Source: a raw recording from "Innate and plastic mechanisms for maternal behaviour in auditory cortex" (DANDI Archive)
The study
The authors imaged calcium in excitatory or inhibitory neurons of the auditory cortex of female mice while playing pure tones, recorded pup distress calls, or calls morphed to be faster or slower. They ask how much of the cortex's sensitivity to pup calls is innate and how experience with pups and oxytocin shape it.

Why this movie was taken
It is one of many recordings made to compare pup-experienced and pup-naive females; it was not chosen for what it shows and may be uneventful. The animal (Mus musculus, C57BL/6) is a virgin female co-housed with a mother and litter. Left auditory cortex was imaged in vivo by two-photon microscopy, with a calcium indicator (type not recorded) in excitatory neurons; a cell brightens as calcium rises with firing. Pup calls morphed in tempo (changed interval between syllables) were played, but sound times are not stored. One grey panel; 232 frames, 0.256 s apart, 0 to 59.14 s, excerpted from raw frames 393-626 of 800. A centred running mean of 3 frames (0.8 s) and 0.6 px smoothing blur fast changes. Contrast is fixed, gamma 0.7, enlarged 1.5-fold. Motion and bleaching are not corrected. Scale not recorded; orientation may be rotated or mirrored.

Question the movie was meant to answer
Which excitatory neurons, if any, change in calcium signal while morphed pup calls are played, and when?

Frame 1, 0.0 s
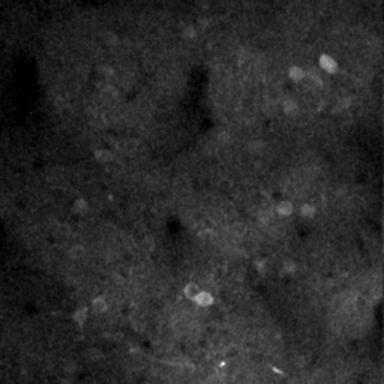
Excitatory neurons of the left auditory cortex lie here among a dim felt of their own dendrites and axons, the neuropil, while the dark gaps are probably blood vessels or their shadows, which carry no indicator. In auditory cortex generally, thalamic and local cortical inputs drive these cells, and inhibition keeps their firing brief and sparse. Spikes open voltage-gated calcium channels; calcium binds the indicator, and the soma brightens quickly, then fades over roughly a second as calcium is pumped out. Pup calls are trains of syllables, so changing the interval between them tests whether these neurons are tuned to the natural tempo, in a virgin whose co-housing may have broadened or sharpened that tuning.

At this moment most of the population looks quiet: only a score or so of somata rise above the neuropil, most of them faintly. One cell of a touching pair is bright throughout while its neighbour is a ring, the usual sign of indicator kept out of the nucleus. Evenly filled somata, such as the brightest oval cell, may be firing, may express heavily, or may have indicator in the nucleus, as stressed cells can. Short bright segments are probably neurites crossing the plane. One frame cannot separate activity from expression; only brightening and decay will.

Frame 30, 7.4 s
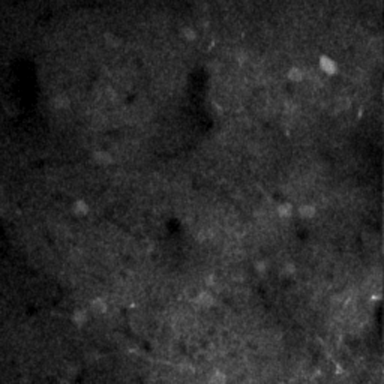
Individual excitatory neurons fire one after another rather than as a group, which fits the sparse firing typical of auditory cortex. The touching pair fades within about 2.6 s, so its brightness at the start was mostly calcium from recent firing, not just strong expression. A cell to its upper right peaks near 1.3 s and is almost spent by 3.6 s. One of the side-by-side somata brightens around 1.3-2.6 s. By 2.6 s a soma on the opposite side lights up together with its proximal dendrites, and a pyramidal-shaped cell below it stays bright with its process through 3.6 s. The first still glows faintly at 7.4 s, longer than the one-second decay I suggested, probably from a larger burst or slow indicator.

Separate neurite segments flash at 3.6 and 4.9 s without an obvious soma, probably belonging to cells outside the plane. The brightest oval cell barely changes, favouring heavy expression or nuclear filling. Without sound times, the staggered firing could be call-driven or spontaneous.

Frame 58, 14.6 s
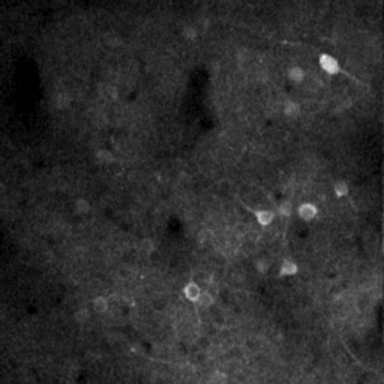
Firing shifts here from scattered single cells to a near-synchronous group. At 8.2-8.7 s the round soma beside the brightest oval cell lights up, along with two somata flanking a steadier neighbour. The flanking pair fades over the next 1-2 s. The round cell then fires a second, larger burst at about 10.8-11.3 s, just after the soma below it joins at 10.2-10.5 s; both have dimmed by 13.3 s. The small cell that fired near the start of the recording fires again, alone, at about 12.5-12.8 s.

Then, between about 14.1 and 14.6 s, at least six neurons brighten: the flanking pair again, the oval cell, a cell farther out, a pyramidal-shaped cell below and a ring-shaped cell touching a dimmer one. Several proximal dendrites light up too, probably from back-propagating spikes. A slight focus shift could sharpen processes, but unchanged neighbours argue against it as the main cause.

The flanking pair's repeated co-activation suggests shared input, perhaps a call or a spontaneous cortical event. The oval cell's rise corrects my earlier emphasis: whatever sets its high baseline, it responds.

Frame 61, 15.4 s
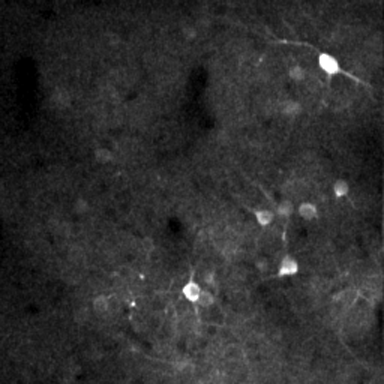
The co-active group now splits: some neurons keep firing while others are already clearing calcium. The ring-shaped cell and the pyramidal-shaped cell below the flanking pair climb through 15.4 s, and the oval cell reaches the display limit by about 15.1 s, probably because each fires a burst rather than a single spike, although the 0.8 s averaging stretches any rise. Of the flanking pair, the cell farther from the ring-shaped one dims clearly after 14.8 s and its partner dims more modestly, so shared input may start these cells together but does not hold them active equally long.

Calcium also rises in the oval cell's dendrites on opposite sides of its soma, consistent with spikes back-propagating into the arbor. Fine processes and two compact spots near the ring-shaped cell brighten too. One of these spots flashed at the same place at 4.9 s, so it is probably a recurrently active neurite. The small dark shadows of unlabelled cells and the constantly visible neurites stay sharp as these processes come and go, so most of the change is calcium rather than a focus shift.

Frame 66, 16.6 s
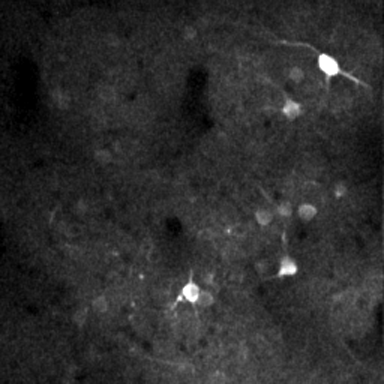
The earlier co-active group is winding down unevenly as another neuron begins to fire. The soma below the round cell near the oval neuron, last active around 11.0 s, starts to brighten near 16.1-16.4 s and is clearly lit at 16.6 s, with faint processes leading from it. Its round neighbour stays dim, although both fired at 10.2-11.3 s, so the two are not locked together and this cell probably receives partly separate input.

Calcium is clearing from the outlying cell and from the flanking cell nearer the ring-shaped neuron, while its partner now holds nearly level. The pyramidal-shaped cell dips near 15.9 s and brightens again by 16.6 s, so it probably fires a second time. The ring-shaped cell holds a plateau near the display limit, which may hide continued firing. The oval soma is at the display limit, so its course is hidden, although its finest branches fade.

A thick process beside the ring-shaped soma lights up at 16.4-16.6 s, more than a second after that soma began to rise. Unlabelled shadows and steady neurites nearby do not change, so this is probably a calcium event, either local to one of this cell's dendrites or in another cell's neurite.

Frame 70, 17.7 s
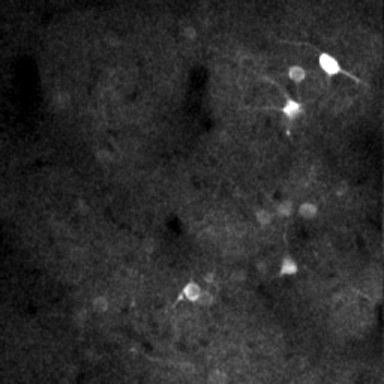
Activity passes to the two neurons near the oval cell while the earlier group clears its calcium. The lower soma rises steeply by 16.9 s and stays very bright to 17.7 s, which suggests a burst. Two of its dendrites light up along with it, as spikes back-propagating into the arbor would produce. A compact spot below it brightens from about 17.4 s. The same spot was lit at about 4.6-7 s while this soma was silent, so it probably belongs to another cell's neurite.

The round neighbour, dim until 17.2 s, starts rising around 17.4 s and is clearly active at 17.7 s, its rim brighter than its centre, as expected for mostly cytoplasmic indicator. At 10.2-11.3 s the round cell also rose just after the lower one, though it fired without it at 8.7 s. The lower cell may therefore tend to lead, or the pair may share loosely timed input; two joint events cannot establish a sequence.

The ring-shaped, pyramidal-shaped and outlying cells dim, probably as firing slows and calcium is pumped out. The oval soma remains saturated, though its branches fade.

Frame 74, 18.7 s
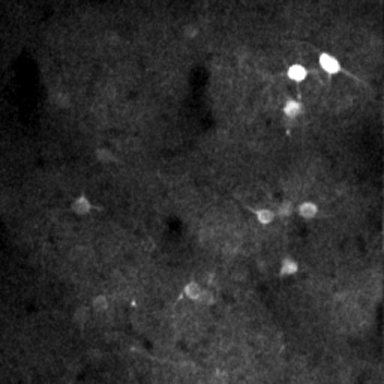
The round neuron beside the oval cell now fires strongly, while its lower neighbour is already clearing calcium. The round soma climbs from 17.7 s to near the display limit by 18.2 s, and processes brighten around it, including one running down toward the lower soma; spikes probably back-propagate into these dendrites. The lower cell's dendrites fade before its soma does, as expected if thin processes, with more membrane for their volume, clear calcium faster.

At 18.4-18.7 s a second, separate group starts: the flanking pair brightens together again while the cell between them does not, and a distant soma on the far side of the field lights up with its proximal processes. This is the pair's third joint rise, after 8.7 s and 14.1-14.6 s, which strengthens the case for shared input. The roughly 5 s spacing could reflect repeated sounds, but three events without sound times cannot show that. The ring-shaped cell keeps dimming and does not rejoin the pair.

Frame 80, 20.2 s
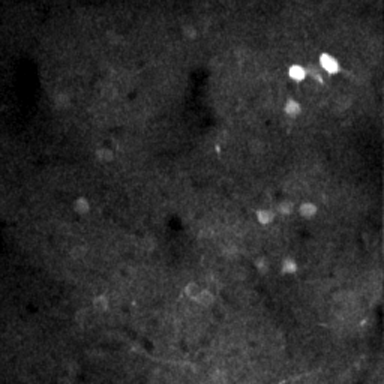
The third joint response of the flanking pair is short-lived: these neurons stop firing strongly and clear calcium, but not together. The cell nearer the ring-shaped neuron climbs until about 19.2 s, then fades, while its partner peaks slightly earlier and sinks more gently. The distant soma that joined them also dims, as does the lower neuron near the oval cell, so no new large group follows. The round and oval somata stay saturated, which hides whether they are still firing.

By 20.2 s the flanking somata look like filled discs rather than rims. The same change followed their earlier bursts, with the rim falling faster than the centre, so it probably reflects calcium or indicator that lingers over the nucleus. Unlabelled shadows and steady neurites stay sharp meanwhile, so the focal plane has probably held.

A short structure between the round and oval cells lights up from 18.9 s, peaks at about 19.5 s and then decays. It starts just as the flanking pair peaks and is probably a process, or the edge of a soma, belonging to another active neuron. A compact segment in mid-field brightens at about the same time.

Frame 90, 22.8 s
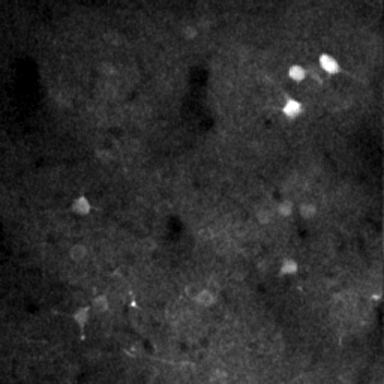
The lower neuron near the oval cell fires another burst, this time without its round neighbour. Its soma starts rising at 21.5 s and nears the display limit by 22.0 s, as two dendrites light up, probably from back-propagating spikes. By 22.8 s the dendrites have faded but the soma is still bright, as in its previous burst, which is consistent with faster calcium clearance in thin processes. This is the cell's third rise, after about 10.5 and 16.5 s, again about 5-6 s apart; repeated input is possible but unproven. The round cell keeps dimming and is now below saturation, so its calcium really is clearing.

On the far side of the field, a pyramidal-shaped neuron and its processes start to brighten at about 21.0 s, peak near 21.5 s and fade by 22.8 s. Long neurites seen nearby at 20.7-21.0 s may not belong to it. The pyramidal-shaped cell below the flanking pair also rises modestly at about 22.0-22.3 s. The distant soma rises again at 22.8 s, while the flanking pair returns toward baseline, so its earlier coincidence with them was not obligatory.

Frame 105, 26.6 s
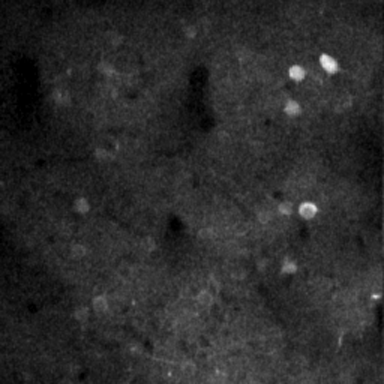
The flanking pair now separates: the cell farther from the ring-shaped neuron fires hard while its partner does not. A weak joint event comes first. At about 24.6-25.1 s the partner, the pyramidal-shaped cell below and a faint far-side soma beside a large dark gap rise within about half a second, and the round cell near the oval neuron recovers from 24.6 s, up by roughly 40% at 25.6 s, probably from renewed firing. The partner has faded by 26.1 s. The stronger flanking cell starts rising around 25.3 s and is a bright ring by 26.1-26.6 s, its dark centre fitting indicator kept out of the nucleus. The steady neuron between them does not brighten, so a focus shift cannot easily explain this rise. Shared input may still bias the two cells, but each probably also has its own drive.

The lower neuron near the oval cell only clears calcium, dimming for nearly 4 s; a large burst or slow indicator could explain this tail. No new burst is visible by 26.6 s, when 5 s spacing would predict one, which weakens my suggestion of regular repeated input. The distant soma and far pyramidal-shaped cell return toward baseline.

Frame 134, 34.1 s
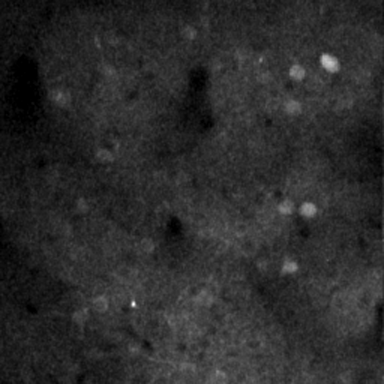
The flanking pair becomes active again while most earlier responders clear calcium. The stronger cell loses most of its rise by 29.2 s, brightens again by 30.2 s, stays bright at 31.5 s and fades by 34.1 s. Two separate bursts fit this better than one long discharge, and the neuron between the pair stays steady, so focus drift is an unlikely cause. Its partner rises only weakly around 30.2 s, suggesting shared but unequal drive. This rise comes about 4-5 s after the last, so my doubts about recurring input were perhaps too strong; calls or spontaneous rhythm remain possible.

The pyramidal-shaped cell below starts rising with the stronger flanking cell at about 30.2 s and peaks near 31.2 s. The far-side soma beside a large dark gap leads them, brightening from 29.2 s around a compact spot, possibly its own neurite, and peaking near 29.7 s.

The round and lower neurons near the oval cell dim without another strong burst. The oval soma keeps sinking and loses roughly half or more of its remaining rise between 26.6 and 34.1 s, far more slowly than the 1-2 s decay of most other cells. Nuclear or heavily expressed indicator could prolong its decay, as could continued firing.

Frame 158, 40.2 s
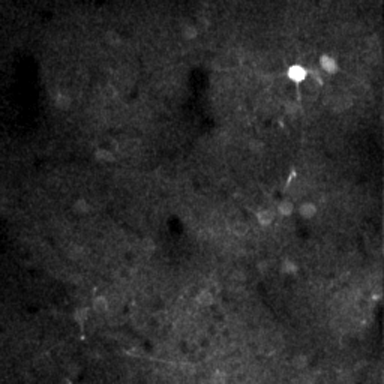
The flanking pair now splits the opposite way: the neuron that responded weakly in the last two episodes starts firing at about 35.3 s and peaks near 36.1 s, while its stronger partner only clears calcium. The active cell shows a bright rim and one proximal process, then loses most of its rise by 37.1-38.1 s, as a brief burst would. The unequal drive I proposed is therefore not a fixed ranking; each cell probably has its own changing input.

After that the population is quiet until the round neuron beside the oval cell climbs to the display limit between 39.2 and 40.2 s. Several processes light up with it, probably dendrites invaded by back-propagating spikes. Its lower neighbour stays dim and the oval soma dims slightly, so this burst is not shared locally.

A neurite above the flanking trio brightens from 39.2 s, slightly before the round soma rises, and peaks near 40.0 s. It probably belongs to another cell, and because fixed structures around it do not change, its brightening is probably a calcium event.

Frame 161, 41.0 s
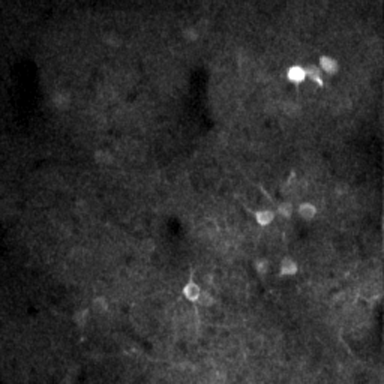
A near-synchronous ensemble fires again, and its membership closely matches the group of 14.1-14.6 s. Both flanking neurons begin to rise at about 40.7 s and brighten further by 41.0 s, along with the pyramidal-shaped cell below and a smaller neighbour beside it. The ring-shaped cell, barely detectable at 40.2 s, appears by 40.7 s and is bright at 41.0 s, with processes at opposite poles that probably carry back-propagating spikes.

The neuron between the flanking pair does not brighten, and the shadows of unlabelled cells and steady neurites keep their contrast, so focus drift cannot account for the pattern. Recurrence after about 27 s favours common input, perhaps a call or a spontaneous network event, acting on cells that otherwise fire separately.

The oval cell does not visibly join this time. The round cell stays saturated as its processes dim. The short structure between them, which also flared at 19.5 s after the round cell's earlier burst, brightens from about 40.2 s, before the ensemble does. It is probably another cell's edge or dendrite, and it may share input with the round cell.

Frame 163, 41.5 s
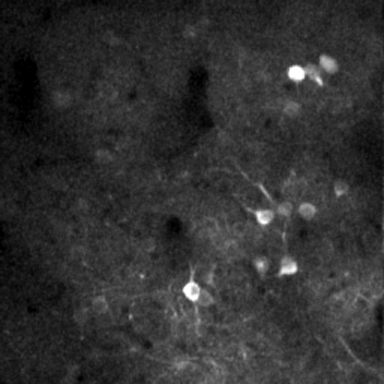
The ensemble gains another member while most of its neurons keep firing. The outlying cell, part of the 14.1-14.6 s group, is barely visible at 41.0 s, starts rising at 41.2 s and is clear by 41.5 s, which strengthens the case for recurring common input, though sound or spontaneous network activity could supply it. The ring-shaped cell climbs until its rim is near the display limit, and the pyramidal-shaped cell brightens too, so both probably fire bursts. The flanking cell nearer the ring-shaped one keeps its calcium high, while its partner levels off and dims slightly by 41.5 s, so again shared onset does not mean equal duration.

A thin process above the pyramidal-shaped cell brightens with its soma, probably as its dendrite carries back-propagating spikes. A long neurite above the flanking trio brightens steeply as well, but its soma is not identifiable. Fine processes light up in several places while steady structures stay unchanged, so the volley probably engages cells whose somata lie outside the plane. The lower neuron near the oval cell, silent at 41.0 s, begins a small rise by 41.5 s, probably a weak late response.

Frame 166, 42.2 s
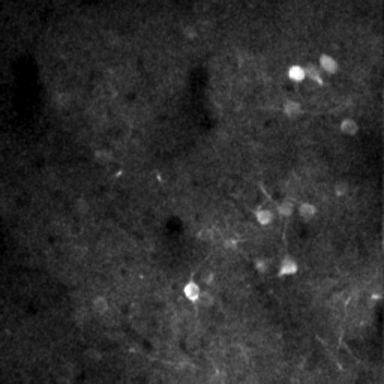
The ensemble is winding down after little more than a second, while different neurons become active. The outlying cell, the last to join, fades markedly by 42.2 s, so its response was brief. The flanking cell nearer the ring-shaped neuron also loses calcium signal, and the ring-shaped and pyramidal-shaped cells dim only modestly, probably because they fired larger bursts. Processes near the ring-shaped soma fade before it does, as fast clearance from thin dendrites would predict. The flanking soma turns from a rim into a more even disc, as after its earlier bursts, probably because its centre clears more slowly than its rim.

Between the oval and outlying cells, a neuron not evident at 41.5 s appears at 41.7 s and becomes a clear ring by 42.2 s. Firing is the likelier cause, since the neuron between the flanking pair stays steady. The lower neuron near the oval cell peaks weakly at about 42.0 s as thin processes appear on opposite sides, possibly its dendrites. Two short neurite segments elsewhere brighten without visible somata.

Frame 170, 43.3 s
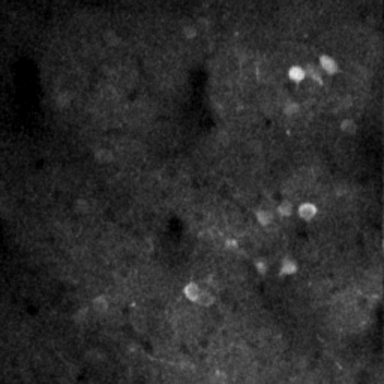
The flanking neuron farther from the ring-shaped cell fires again just as the rest of the ensemble clears its calcium. Having levelled off by 41.5 s, it brightens from 42.5 s and is a strong ring by 43.0-43.3 s. Its partner sinks almost to the level of the steady cell between them, which itself does not change, so focus drift cannot easily explain the opposite courses. After a shared onset, this cell probably gets a second drive of its own, much as it fired in two separate bursts around 26-31 s.

The ring-shaped and pyramidal-shaped cells dim steadily, and the newly active neuron between the oval and outlying cells fades after about a second, as does the lower neuron near the oval cell. The process above the pyramidal-shaped cell is lost before its soma dims fully, consistent with faster dendritic clearance. The neurites that lit up with the volley fade as well, and the ring-shaped cell's touching neighbour stands out again as its brighter partner dims.

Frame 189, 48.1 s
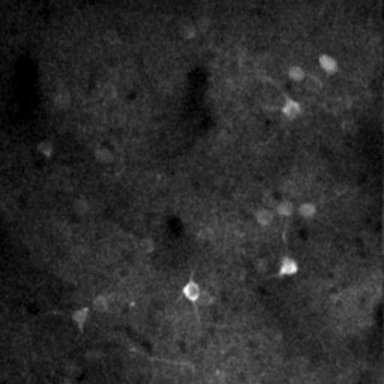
The recurrent ensemble fires twice more, but in different subsets, so its membership is flexible rather than fixed. Between 44.0 and 44.8 s both flanking neurons and the pyramidal-shaped cell below them brighten together, with processes near the pair and above the pyramidal-shaped soma, while the ring-shaped and outlying cells rise only faintly. The flanking pair clears most of its calcium by 47.4 s.

The ring-shaped cell fires a small burst apart from the pair at about 46.3-46.8 s. By 48.1 s the pyramidal-shaped cell fires again, now with the ring-shaped cell, the lower neuron near the oval cell and a faint far-side soma, while the flanking pair stays low. Processes at opposite poles of the ring-shaped soma light up, probably from back-propagating spikes. The steady neuron between the flanking pair argues against focus drift. Common input probably reaches overlapping groups, from calls or spontaneous network activity.

The far pyramidal-shaped neuron starts rising at about 45.8 s, peaks near 46.3 s and shows a smaller second rise near 47.9 s, so its main burst falls between the volleys. The round neuron simply dims, as its calcium clears. A compact neurite spot that has flashed several times at the same place flares again at about 44.0 s, marking it as a recurrently active neurite.

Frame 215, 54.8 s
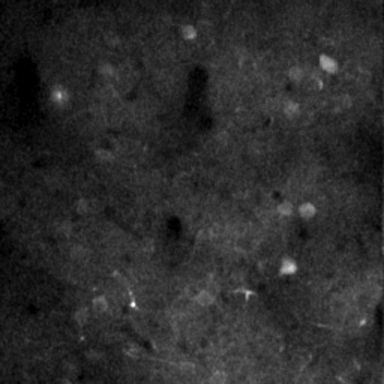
The volley at 48.1 s now decays, and only part of the ensemble fires again. The pyramidal-shaped cell climbs to a peak near 48.9-49.2 s. The ring-shaped cell loses its processes by 49.2 s and most of its somatic signal by 51.5 s, while the lower neuron near the oval cell peaks at 48.4 s and clears over several seconds, probably after a larger burst or continued firing. The short structure between the round and oval cells flares at about 48.9-49.4 s although the round cell stays dim, so the two are not the same neuron.

The pyramidal-shaped cell brightens again from about 52.8 s, and the flanking neuron farther from the ring-shaped cell follows from about 53.3 s to become a bright ring at 53.8 s; the flanking cell is much dimmer by 54.8 s. The steady neuron between the pair does not change, which favours real firing. The other flanking cell has sunk into the neuropil since about 51.5 s and does not join, probably because it is quiet.

Elsewhere, the far-side spot beside the large dark gap lights up from about 50.2 s, sinks by 53.2 s and flares again at 54.0 s. A T-shaped neurite flares at 53.8-54.3 s, and by 54.8 s a beaded process and a separate soma light up. These are probably scattered activity.

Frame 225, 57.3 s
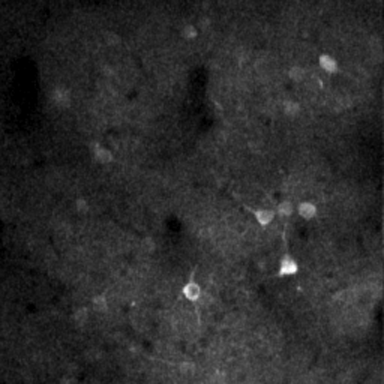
The recurrent ensemble fires again, this time bringing the ring-shaped cell, the pyramidal-shaped cell and the flanking neuron nearer the ring-shaped cell into one volley. The ring-shaped cell and this flanking neuron are faint outlines at 56.8 s and bright by 57.3 s, while the already active pyramidal-shaped cell jumps over the same half second. Processes at opposite poles of the ring-shaped soma, one from the flanking neuron and the one above the pyramidal-shaped cell light up, as back-propagating spikes would produce.

The other flanking cell rises more modestly but starts at least as early, and the steady neuron between the pair again barely changes. The larger joint events, near 14.5, 41, 44, 48 and 57 s, are separated by about 26, 3, 4 and 9 s, which argues against a fixed rhythm; common input from calls or spontaneous activity still fits. The nearer flanking cell's strong return shows that it had been quiet, not lost from the plane. The ring-shaped cell's touching neighbour dims rather than joining.

Before the volley, the T-shaped neurite, the beaded process and the far-side spot gradually dim, consistent with calcium clearance.

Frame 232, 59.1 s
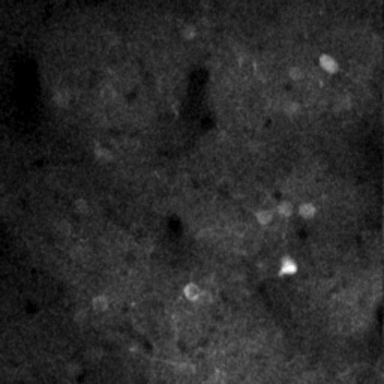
The last volley ends as its neurons stop firing together and clear calcium at different rates. The flanking cell nearer the ring-shaped neuron peaks around 57.6 s and sinks almost to the level of the steady cell by 59.1 s. The ring-shaped cell holds its peak to about 57.9 s, then loses much of its signal. The pyramidal-shaped soma reaches the display limit at about 57.6-58.6 s and has only begun to dim by 59.1 s, probably after a larger burst or with continued firing. The other flanking cell only dims, and no new soma clearly joins.

Dendritic signals vanish before the somata dim: the process above the ring-shaped cell is nearly back to baseline by 58.6 s while its soma still holds close to half of its rise. The shadows of unlabelled cells and steady neurites keep their contrast, so faster calcium clearance in thin dendrites is the likeliest reason. The nearer flanking cell again turns from a wedge into a disc, as after its earlier bursts.

Over the minute, a small, flexible ensemble fired repeatedly among independently active neighbours; without sound times, its link to the morphed calls remains untested.

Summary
Excitatory neurons of the auditory cortex mostly fire sparsely, each under its own balance of excitation and inhibition; in awake rats, sounds strongly drive fewer than 5% of cells at any instant [PMC2214813]. Spikes admit calcium, the indicator brightens the soma and often nearby dendrites, and pumping clears the calcium, over about 1-2 s in most cells here. In the first 8 s single cells lit up in turn. At 14.1-14.6 s at least six brightened nearly together: the two cells flanking a steadier neighbour, the pyramidal-shaped cell below, the ring-shaped cell, the oval cell and an outlying cell. The lower and round neurons near the oval cell then burst in sequence (16-18 s), the lower first, as at 10-11 s. The flanking cells fired together or separately at 18-36 s, and the round neuron alone among the tracked somata at 39-40 s. Most of the first group, without the oval cell, fired again at 40.7-41.5 s, and subsets followed at 44.0-44.8, 48.1 and 57.3 s. Joint onsets of four or more tracked cells occurred seven times, against about three expected had each cell fired independently. Overlapping common input probably recruits these cells flexibly, alongside private drive. Unlabelled shadows and steady neurites kept their contrast throughout, so most brightening of processes was calcium rather than focus drift.

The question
The movie answers this partly. It shows which neurons changed and when: the flanking pair (8.7, 14.1-14.6, 18.4-19.2, 40.7-41.0 and 44.0-44.8 s, plus separate events), the ring-shaped cell (14.1-15.6, 40.7-41.5, 46.6, 48.1 and 57.3 s), the pyramidal-shaped cell (14.1-15.4, 16.6, 25, 31, 40.7-41.5, 44.5, 48.1, 53-54 and 57.3 s), the lower neuron (10.5, 16.5 and 21.5-22 s, weaker at 42.0 and 48.1 s), the round neuron (8.7, 11.3, 17.4-18.2, 25.5 and 39.2-40.2 s) and the oval cell (14.1-15.1 s). The frames at 17.7 and 42.2 s show active cells against the quieter fields at 0.0 and 34.1 s. It cannot show that morphed calls caused any change, or reveal tempo tuning, because sound times are missing; one animal cannot test experience either.

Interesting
1. Touching neurons behaved largely independently. The filled cell was bright at 0.0 s and its ring-shaped neighbour dim; at 17.7, 42.2 and 59.1 s this was reversed. The filled cell rose only faintly in the two largest volleys (15.6 and 41.2 s) and not at 48 or 57 s. Contact may not imply shared input. I am fairly confident of the reversal, less of its cause. Motion-corrected traces with neuropil subtraction, then paired recordings, would test it.

2. The oval cell was evenly filled, saturated until about 23 s after its 14.1-15.1 s rise, and then decayed with a time constant of nearly 10 s, against about 3 s for the round and lower cells and 1-2 s for most others. It was still brighter at 34.1 s than at 0.0 or 59.1 s. Nuclear indicator or heavy expression could slow its decay; continued firing could too. Confidence is high for the slow decay, moderate for its cause. Unsaturated imaging with targeted electrical recording and a nuclear marker would separate these.

3. Part of the ensemble recurred at irregular intervals, with changing members. It could be a loosely connected subnetwork or a state-dependent response. Changing membership alone would not rule out sound drive, since repeats of one sound recruit different ensembles in auditory cortex [PMC12685297]. Confidence is moderate for recurrence, low for mechanism. Comparing silence with timed calls, tracking arousal, and optogenetically stimulating single members would test it.

